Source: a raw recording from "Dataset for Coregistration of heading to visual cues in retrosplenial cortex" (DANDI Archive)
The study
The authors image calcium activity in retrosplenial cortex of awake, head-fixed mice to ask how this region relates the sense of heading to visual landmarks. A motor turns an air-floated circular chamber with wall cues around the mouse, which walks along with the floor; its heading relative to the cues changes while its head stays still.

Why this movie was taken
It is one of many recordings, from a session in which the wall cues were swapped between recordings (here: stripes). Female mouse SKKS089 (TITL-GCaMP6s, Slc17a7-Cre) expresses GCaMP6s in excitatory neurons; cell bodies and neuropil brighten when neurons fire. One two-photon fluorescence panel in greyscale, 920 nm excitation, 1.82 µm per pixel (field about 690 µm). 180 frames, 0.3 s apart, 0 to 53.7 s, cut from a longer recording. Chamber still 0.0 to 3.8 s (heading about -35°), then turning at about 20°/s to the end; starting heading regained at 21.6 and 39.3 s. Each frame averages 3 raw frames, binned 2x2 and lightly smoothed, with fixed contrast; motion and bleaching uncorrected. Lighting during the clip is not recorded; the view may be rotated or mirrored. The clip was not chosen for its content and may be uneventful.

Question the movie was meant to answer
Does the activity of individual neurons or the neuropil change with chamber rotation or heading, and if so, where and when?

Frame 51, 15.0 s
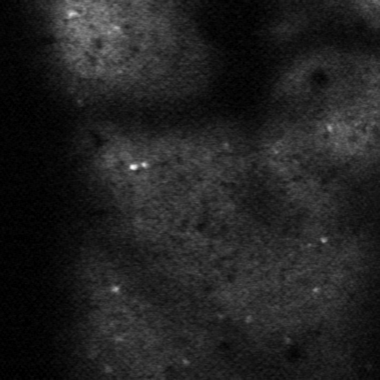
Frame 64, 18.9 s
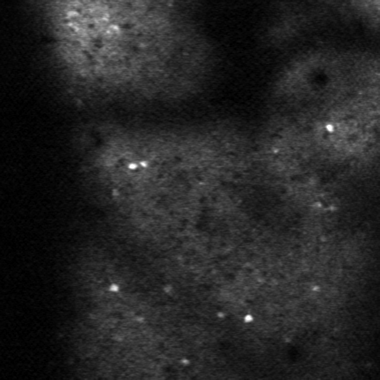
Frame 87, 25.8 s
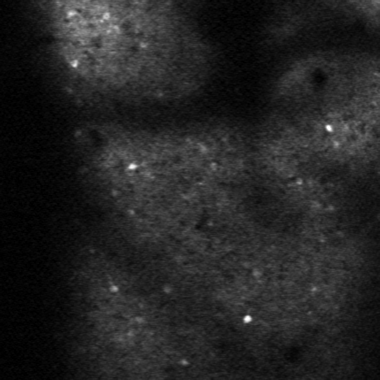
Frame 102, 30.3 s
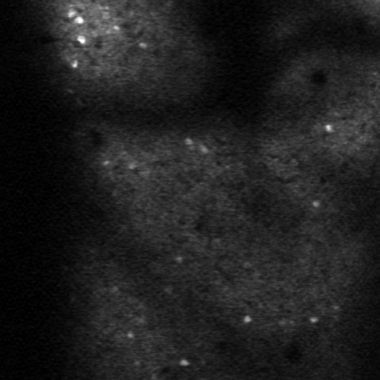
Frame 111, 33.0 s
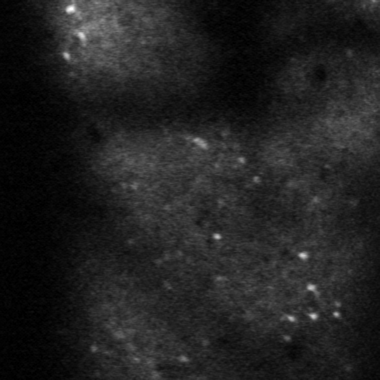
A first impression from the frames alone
Two neuronal groups alternate at nearly the turn period after the first part-turn. Seen: the first group is bright from 13-17 s to about 28 s, returns together at 33.6 s and dims through 39-43 s. The second group lights mainly at 26-33 s and 44-53 s. The alternation is therefore roughly one cycle per turn (17.7 s). Inference: a broad, half-turn population modulation by heading, cues or motor state, rather than narrow heading cells. The focal plane slides during both second-group epochs. However, the joined pair began brightening at 25.8-27.6 s and 45.6-45.9 s and the lateral soma rose by 27.6-28.2 s and 44.4 s, all before the large movements.

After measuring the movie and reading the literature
Two-group alternation cannot be separated from focus slides
Two sets of brain cells in a mouse inside a turning chamber seem to take turns lighting up, but almost every time the second set was bright the image had also slipped out of focus, and the pattern was missing from the first turn, so it does not show that the cells follow heading.

The test that would decide this, a z-reference stack with running or video traces, is not available, so the cause stays untested. What is seen: three separated somata brighten at 12.5-16.5 s, fade by 32 s, return together at 33.6 s and decline again; six others light at about 27-33 s and 44-53.7 s. From 13 s the group averages correlate at about -0.55. One turn pair of two shows the roughly one-turn recurrence; from turn one to two, population similarity is negative at every lag tested.

The same epochs contain focal slides. A focus axis built from neuropil more than 30 pixels from every named cell correlates with the groups at -0.76 and +0.88, and 35 of the 37 frames with group two on are out of the baseline plane. Across the field, 21 of 129 ROIs follow this axis and 19 of 129 oppose it, against chance limits of 8 and 2. Controlling for it turns the opposition into a positive correlation of 0.37.

That is confounding, not proof of artefact. The lateral soma and joined pair (3 of 6 cells) begin to rise at low level before the drift in turn two, and 1 of 6 in turn three, so the reader's early-onset point is partly right. One group-one cell starts falling before the drift. At matched focus group one still varies from 0.12 to 0.89, and the three row cells decay like calcium after the plane returns. Near-focus frames cannot test the alternation, because group two is on in only 2 of 89.

Heading is possible but unsupported. Turns two and three align at zero offset, and a heading model beats the focus/motion model for four group-two cells, though not for group one. But the two largest displacements fall at nearly the same heading, and turn one fails.

None of five other movies recurs with the turn in both turn pairs. One recurs at the interval between two displacements, a single pair; the ten pairs in the same mouse's other recording are inconsistent.

Processing: three-frame averaging and fixed contrast can smear and clip amplitudes but should not make opposite groups. A single plane without z correction could, and an excerpt of under three turns can make chance repetition look periodic.

Nearest paper: the source, PMC10082791, with reliable heading cells tiling all directions. Nothing firmly new is left.

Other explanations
1) Movement- or state-linked ensemble activity, with the focus slide a by-product, about 25%. FOR: pre-drift onsets and in-focus decays above; in rec_16005565 similarity is 0.43 at the 21.0 s interval between displacements and 0.19 at the 18.5 s turn, excluding ±1.5 s. AGAINST: 1 event pair only; in rec_16005539 the 10 event pairs give r from -0.16 to 0.27, only 1 of 10 above the 95th percentile of lags; in the main movie the event lag (0.23) is no better than the turn lag (0.26).
2) Heading or landmark modulation, established only after turn 1, about 20%. FOR: turns 2 and 3 align (offset 3°, R=0.83, 74 ROIs; zero offset beats all 29 shifts, median r 0.29); a heading model from turn 2 predicts turn 3 better than the focus/motion model for lateral, row 1, row 2 and row 3 (0.90, 0.90, 0.88, 0.59 versus 0.79, 0.55, 0.65, 0.23), though not for group 1 (0.24, -0.09, 0.20 versus 0.72, 0.44, 0.50). AGAINST: the two largest displacements lie at -168° and 170°, so heading and slides are confounded; turn 1 fails (median r -0.09; offset -163°, R=0.23).
3) Slow intrinsic sequence, about 5%: peak-sorted rasters look sequential as sorted data must; too few cycles.

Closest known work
Nearest: PMC10082791 (opened in part): same dataset and heading-tuned RSC cells; differs in that preferred headings tile the circle and are tested over many turns. Nothing firmly new is left beyond it.
PMC7318612 (opened): z-motion during locomotion mimics activity, mainly in synaptic boutons; it says larger structures change little for a few microns, which counts somewhat against my focus account for somata.
PMC7438634 (opened): running-facilitated and running-suppressed RSC neurons; running was measured there, not here.
PMC10060160 (opened): thalamic head-direction drift and cue realignment; turn 1 here shows no clear coherent rotation.
PMC10781645 (opened): ultraslow entorhinal sequences; loose resemblance only.

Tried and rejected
- My own earlier claim that the groups alternate only because of focus, from vanishing opposition near focus (r 0.02/0.28): withdrawn as decisive, since only 2 of 89 such frames have group 2 on.
- My earlier claim that drift starts before group 2 rises: wrong for 3 of 6 cells in turn 2; the reader's early-onset point is partly right at low amplitude.
- Focus axis contaminated by cell glow: tested with masks >30 px away, dark spots, and half-fields; all agree at r>=0.98.
- Regression on 8 proxies: 68-88% of variance, but 88% of a decaying control cell too, so overfitted and not used.
- Pure artefact: rejected by focus-matched variation and in-focus decays.
- Event locking as a rule: rejected, inconsistent in rec_16005539.
- First registration script failed and was rewritten.

